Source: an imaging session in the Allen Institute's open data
# One picture, several ensembles: visual cortex in a hard-running mouse

The same photograph was flashed again and again, and the neurons that answered it kept changing. One ensemble would hold the job for a few seconds. Then, between one flash and the next, a largely different ensemble took over. This happened on about one repeat in five. The mouse, which was paid to report changes of picture, was more likely to report one falsely at those moments. The probable cause is a movement of the eyes, although no eye record was available to confirm it.

A second surprise lay in depth. A thin band of cells, possibly near the top of layer 4, marked the beginning and end of each flash, and many cells just beneath it fell quiet after each flash. Cells at the very top of the cortex cared most about change.

## The circuit and the experiment

Primary visual cortex receives the retina's signals through the thalamus, mainly in layer 4. Layer 2/3 recombines them and passes them to other cortical areas. Above it lies layer 1, where sparse inhibitory neurons sit among axons from higher cortex, higher thalamus and arousal systems. Each visual neuron views a small patch of retina, so what it sees depends on where the eye points.

In this five-month-old female mouse, neurons of all classes made the calcium indicator jGCaMP8s, tethered to ribosomes to keep it in cell bodies. Excitatory and inhibitory cells therefore appear together, unlabelled. Eight planes, each 400 µm wide and stacked at nominal depths of 35 to 269 µm, were imaged about 11 times a second. They held 3,660 neurons. Fluorescence, or activity inferred from it, stands in for firing throughout.

The mouse was in training on a change-detection task with eight natural pictures. A picture appeared for 0.25 s every 0.75 s, with grey in between, and licking when it changed earned water. Five minutes of grey came before and after the hour-long task, and a film closed the session.

The mouse was capable but impatient. It caught 85 of 98 changes in the first 40 minutes, then only 7 of 85. It spoiled 77% of all trials by licking early. It also ran for 83% of the task, and its median speed was 41 cm/s. The basic visual responses were ordinary: 59% of cells brightened by at least 10% to some picture, typically to two of the eight.

All numbers below come from this one session unless another study is named.

## The ensemble for a picture switches abruptly

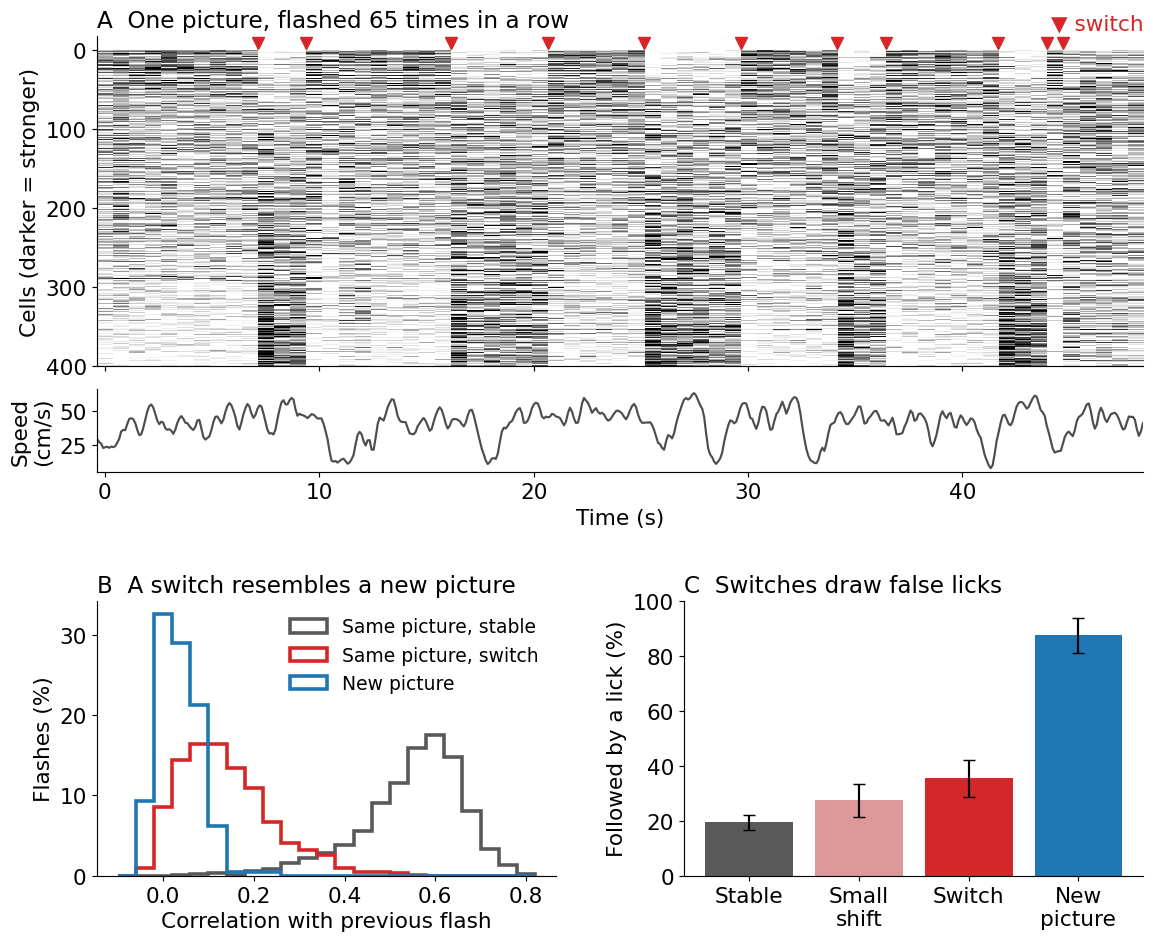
Panel A shows a particularly clear stretch, with 400 cells answering a single picture. Whole blocks of cells drop out together, others take their place, and later the first set returns.

Call it a switch when the population pattern jumps, between consecutive flashes, by more than that picture's responses typically stray from their average. Switches occurred on 21% of 4,410 repeats. All eight pictures had them, though they stood out most clearly for the five that drove the most cells. They came in a range of sizes, so the versions of an ensemble are probably points on a continuum.

A switch was nearly as large as a change of picture (panel B). Activity on consecutive stable flashes correlated at 0.57 across cells. Across a switch the correlation was 0.12, and across a real change it was 0.03. The whole depth switched together: when the upper four planes switched, the lower four did so 86% of the time, against 5% otherwise. Of all clear responses of a cell to a picture, 57% differed at least twofold between the two most opposed versions, where chance gave 2%. As many rose as fell.

This is not cells slipping in and out of focus. A cell that moved into focus would gain for every picture. In fact, when a cell's responses to two pictures were both affected, they moved in opposite directions 49% of the time. Yet the cause was something general, because the state reached under one picture carried over to the next picture's ensemble (correlation 0.45, with slow trends removed).

The balance also shifted through the hour. Versions that made up 15% of flashes in the first quarter made up 82% in the last. Average patterns from those two quarters correlated at only 0.44 to 0.67, against 0.88 to 0.97 within the first. Part of this drift ran along a path that the cells could travel in under a second. But even the early and late flashes closest in version correlated at only 0.57 to 0.74, so a slower change, such as habituation, probably adds to it.

Picture identity survived all this. A linear readout trained on the first 15 minutes named the picture on 92% of flashes in the last 15, and did as well on switches as on stable flashes.

## Bursts in the grey gap foretell a switch

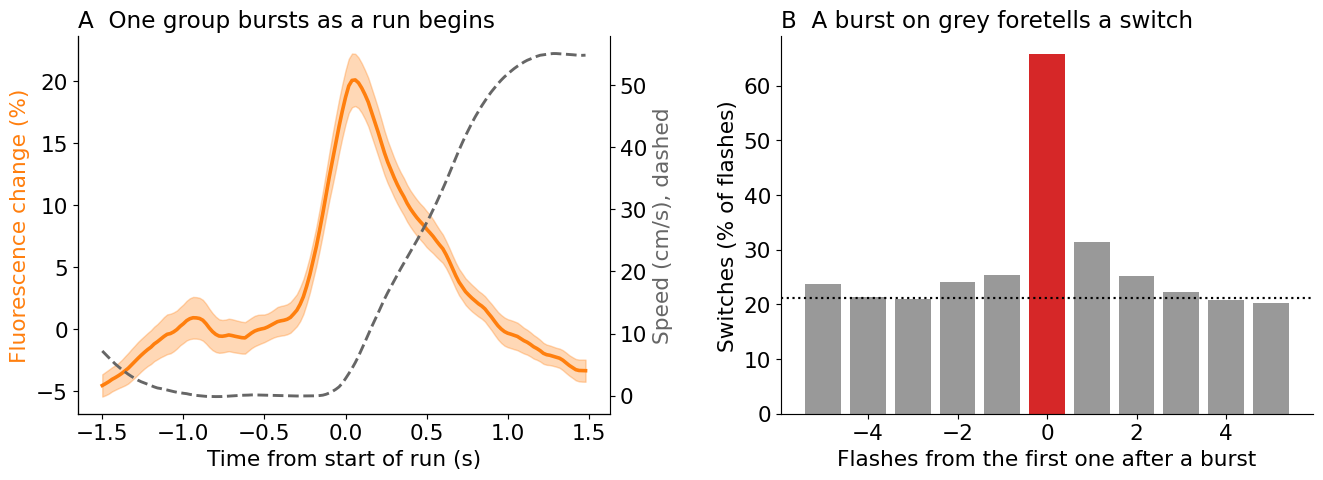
On the long grey screen after the task, several groups of cells fired brief collective bursts. Three of six such groups, 411 cells in all, proved to be closely tied to switching. When one of them burst in the gap between pictures, the next flash brought a switch in the other cells 66% of the time, against 16% otherwise. Peaks of activity in randomly chosen cells led to a switch only about a third of the time. The link was largely confined to that one flash (panel B). It held during steady running without licking, at 55% against 10%. Only 30% of switches had a detected burst before them, however.

One group of 165 cells burst as the mouse set off, on 70% of 40 starts during the task (panel A). Its signal reached half height about 0.1 s before the wheel moved and stayed there for half a second. Of the switches that followed its bursts, 81% went the same way, towards the versions common early in the session. The other two groups did not share this bias. Switches in general went with movement. They occurred on 45% of flashes around starts and stops, 12% during steady running and 6% during stillness.

Rapid eye movements, or saccades, would explain much of this. Head-fixed mice make saccades of about 10 degrees. These excite visual cortex even on a grey screen, in a direction-specific way, through the pulvinar nucleus of the thalamus (Miura and Scanziani, 2022). On this reading the burst is the saccade's signal, and the switch is the same picture landing on a different piece of retina. Part of the shift over the hour would be a change in resting gaze. This remains an inference, and it needs unusually restless eyes: mice in that study made about three saccades a minute, against some 15 switches a minute here. Eyelid or pupil changes, or an internal change of cortical state, could contribute.

## False licks are commoner after a switch

While the mouse was engaged, it licked after 35% of 198 switches and 19% of 847 stable repeats, counting only moments when it had not just been licking (first figure, panel C). Smaller shifts fell in between, at 27%. Real changes drew licks 87% of the time. The effect remained after allowing for speed, picture, time in the session and time since the last lick. It vanished when the mouse lost interest, at 5% against 4%.

The link is only a correlation. Preparing to lick might itself alter the pattern, and part of the effect may arise that way. Judged only from the first 0.2 s of the response, before any lick, switches had a weaker effect: 29% against 22%, which was only just significant. Restlessness could also cause both a glance and a lick.

A plausible mechanism is release from adaptation. A switch recruits cells that have been resting, so it imitates a new picture, but only faintly. The average response was about 20% larger on a switch than on a stable repeat, and about 80% larger on a real change. A downstream circuit that watched total activity would be fooled occasionally, as this mouse may have been. One that merely compared consecutive patterns would be fooled far more often.

## A thin band marks the start and end of each flash

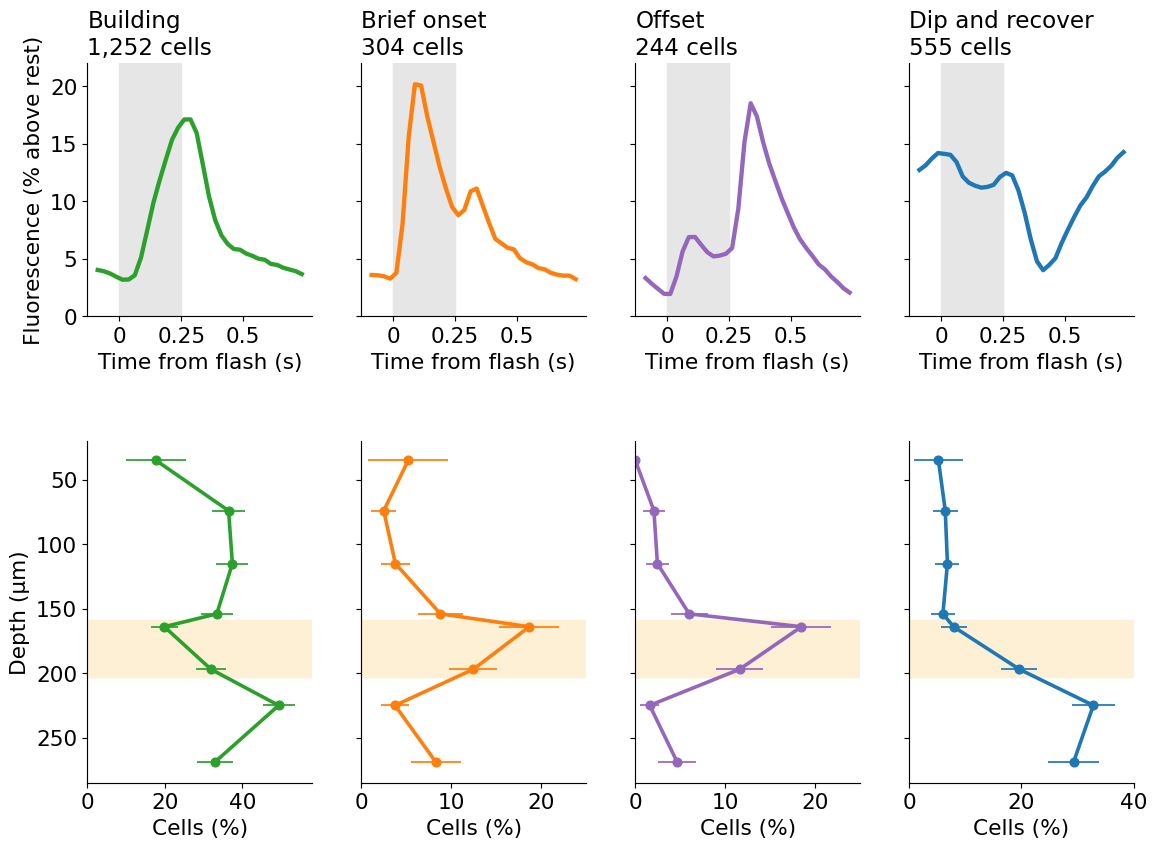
The upper row shows four time courses, with the picture's presence shaded grey, and the lower row shows where each was found. A cell can belong to more than one group. The commonest cells built up throughout the flash and peaked at about 0.26 s, as calcium would under sustained firing. Brief-onset cells peaked at about 0.1 s and faded while the picture was still on. Offset cells peaked about 0.09 s after it disappeared.

The two fast kinds were concentrated in a narrow band. Together they made up 5 to 6% of cells down to 115 µm and 13% at 154 µm. They reached 31% at 164 µm and 21% at 197 µm, then fell back to 5% at 225 µm. A smaller rise, to 12%, appeared in the deepest plane. The band is thus roughly 30 to 50 µm thick, or a few cell bodies.

It was present early and late in the session, in uncorrected fluorescence, and among cells of equal noise. Brief-onset cells were commonest at 164 µm for each of the eight pictures. Differences in indicator speed could sharpen an onset response, but could not create a response to offset.

The bursting cells favoured the same two planes, forming 18 to 20% of cells there, about 4% in the top three planes and 10% in the bottom two. They were mostly different individuals, since only 22% of fast cells belonged to a burst group. The band may be a place where sudden events register, whatever their source.

Depth alone would put the band in layer 2/3. Other work shows that dendrites, inputs and visual responses vary gradually through that layer (Weiler and colleagues, 2022), and that three gene-expression types occupy its upper, middle and lower zones (Xie and colleagues, 2024, preprint). But the tissue here looked deeper than its nominal depth. Cell bodies were smallest and most numerous at 197 µm, as in layer 4. At 269 µm they were a third fewer and distinctly larger, as in layer 5: 19% were more than 14 µm across, against about 1% at 74 to 225 µm. No marker identified the layers. My guess is that the band lies near the top of layer 4 and reflects fast-adapting input from the thalamus.

## Deeper cells are suppressed, and their ramp looks like recovery

In 555 cells, 15% of the total, each flash left a trough. Their fluorescence fell from 14% above rest to 4%, reaching its low point about 0.16 s after the picture went off. It then climbed steadily until the next flash. These cells were 5 to 8% of the population down to 164 µm, but 33% at 225 µm and 29% at 269 µm. About a third were already suppressed while the picture was on, and a fifth were first excited by it.

A ramp before a predictable event suggests anticipation, but a simpler account fits. On the long grey screen, with nothing to expect, these cells were 2.7 times as active as the rest. Their activity late in each gap was only 13% above that grey-screen level. They appear to be steadily active cells that are knocked down by each flash and then recover. No flashes were omitted in this session, so an element of expectation cannot be excluded.

The mouse slowed slightly with each flash, but the trough was nearly as deep when it stood still. The likely cause is inhibition that outlasts the picture's excitation. Inhibition recruited by the offset cells just above would have the right timing, though that link is a guess.

## The top of the cortex signals change and beginnings

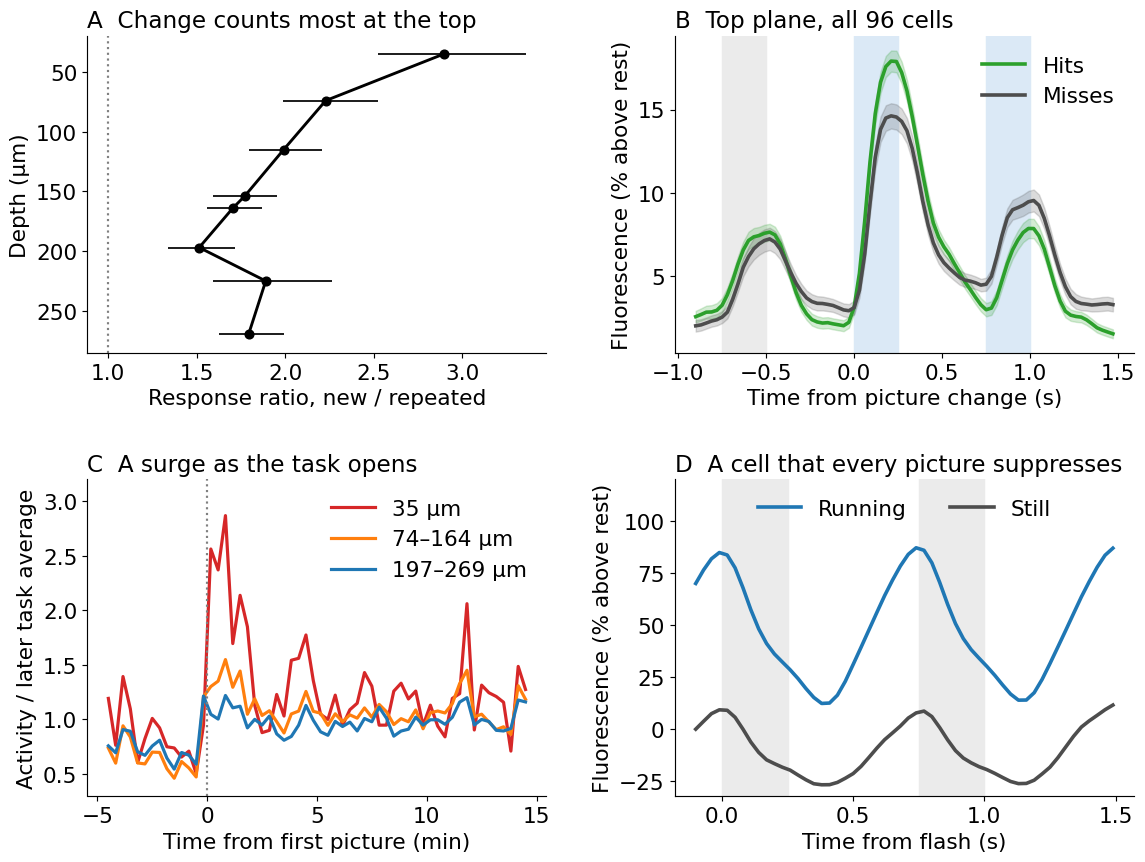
Across all cells, a picture evoked 1.85 times as much response when it first replaced another as on its last repeat. The ratio depended on depth, from 1.5 at 197 µm to 2.9 at 35 µm (panel A). That top plane held only 96 cells, as expected of layer 1 and its lower border. Of these, 22% signalled change for at least seven of the eight pictures, compared with 2.5% of deeper cells. The background glow between cells showed a similar, shallower gradient.

The signal did not need a lick or a reward. The top plane's ratio was 3.3 on hits and still 2.4 on misses (panel B). Most misses came late in the session, so that difference mixes attention, thirst and time. The volume as a whole still identified the new picture on 81 of 89 misses. Whatever failed on those trials, the information had reached this part of the cortex. The top plane also told real changes from switches: its response tripled for a change and rose by only about a third for a switch.

These cells also surged when the task opened (panel C). For two minutes the top plane was 2.2 times as active as in the rest of the hour, while the deepest three planes rose by less than 10%. Twenty-two of its cells had their most active spell then, at more than three times their later average. No other two-minute stretch had more than two such cells. Running speed was about the same as later on. Cells throughout the volume that signalled change for most pictures also greeted the film's opening, at about three times their level on its nine later showings.

Adaptation of picture-specific inputs probably explains the general preference for change. The extra signal at the top may come from layer 1 interneurons pooling many such inputs, along with feedback and arousal signals. The opening surge coincided with the first water as well as the first pictures, so novelty and arousal cannot be separated.

## Running favours the slow responses

Flash responses were 1.7 times larger during running than during stillness, for the same pictures at nearby times. Among about 2,000 picture-driven cells, 42% at least doubled their response, where chance gave 14%. Halving occurred in 10%, about the chance rate. Building cells gained 1.9-fold and brief-onset cells only 1.4-fold. The building cells had their full gain by 0.1 s, so running scaled up their whole response. They may depend more than the fast cells on excitation and inhibition within the cortex, where running could act.

The gain was not a by-product of switching. It remained about 1.7 when running and still flashes were matched for the pattern of the ensemble instead of time.

On the grey screen, running gave no overall boost. It raised 20% of cells and lowered 24%. The dip-and-recover cells tended to rise, with 41% up and 16% down. Offset cells did the opposite, with 15% up and 40% down. These figures rest on less than a minute of stillness, and small movements of the brain probably contribute to them.

## A few unusual cells

Twenty-seven cells were suppressed by all eight pictures. Five of the most consistent lay between 74 and 154 µm, above the main suppressed tier. During running, one of them swung from 87% above rest to 12% with every flash. It stayed near or below rest when the mouse stood still (last figure, panel D). Inhibitory cells that make the peptide VIP are known to ramp between familiar pictures and to be suppressed by them in this task (Garrett and colleagues, 2020). These five may be of that class.

Two cells at 74 µm came alive when the pictures stopped. On the final grey screen they were five to six times as active as during the task, and 3 and 14 times as active as on the identical grey screen before it. Their activity fell by about half within three to four minutes, like a slow rebound from an hour of suppression.

Finally, about 50 cells largely ignored the switching. Each answered its best picture on more than 90% of flashes, and at similar strength whichever ensemble was in charge. Twelve of them answered little else. They occurred at every depth, but 21 lay in the deepest plane. Responses in general were steadiest at the two ends of the stack: about a third changed twofold between versions in the top plane and 43% in the deepest, against 70% at 225 µm. If the switches are shifts of gaze, such cells tolerate a picture's displacement on the retina, perhaps simply because they view a larger patch of it. That tolerance would help a mouse with moving eyes to tell whether the world has changed.

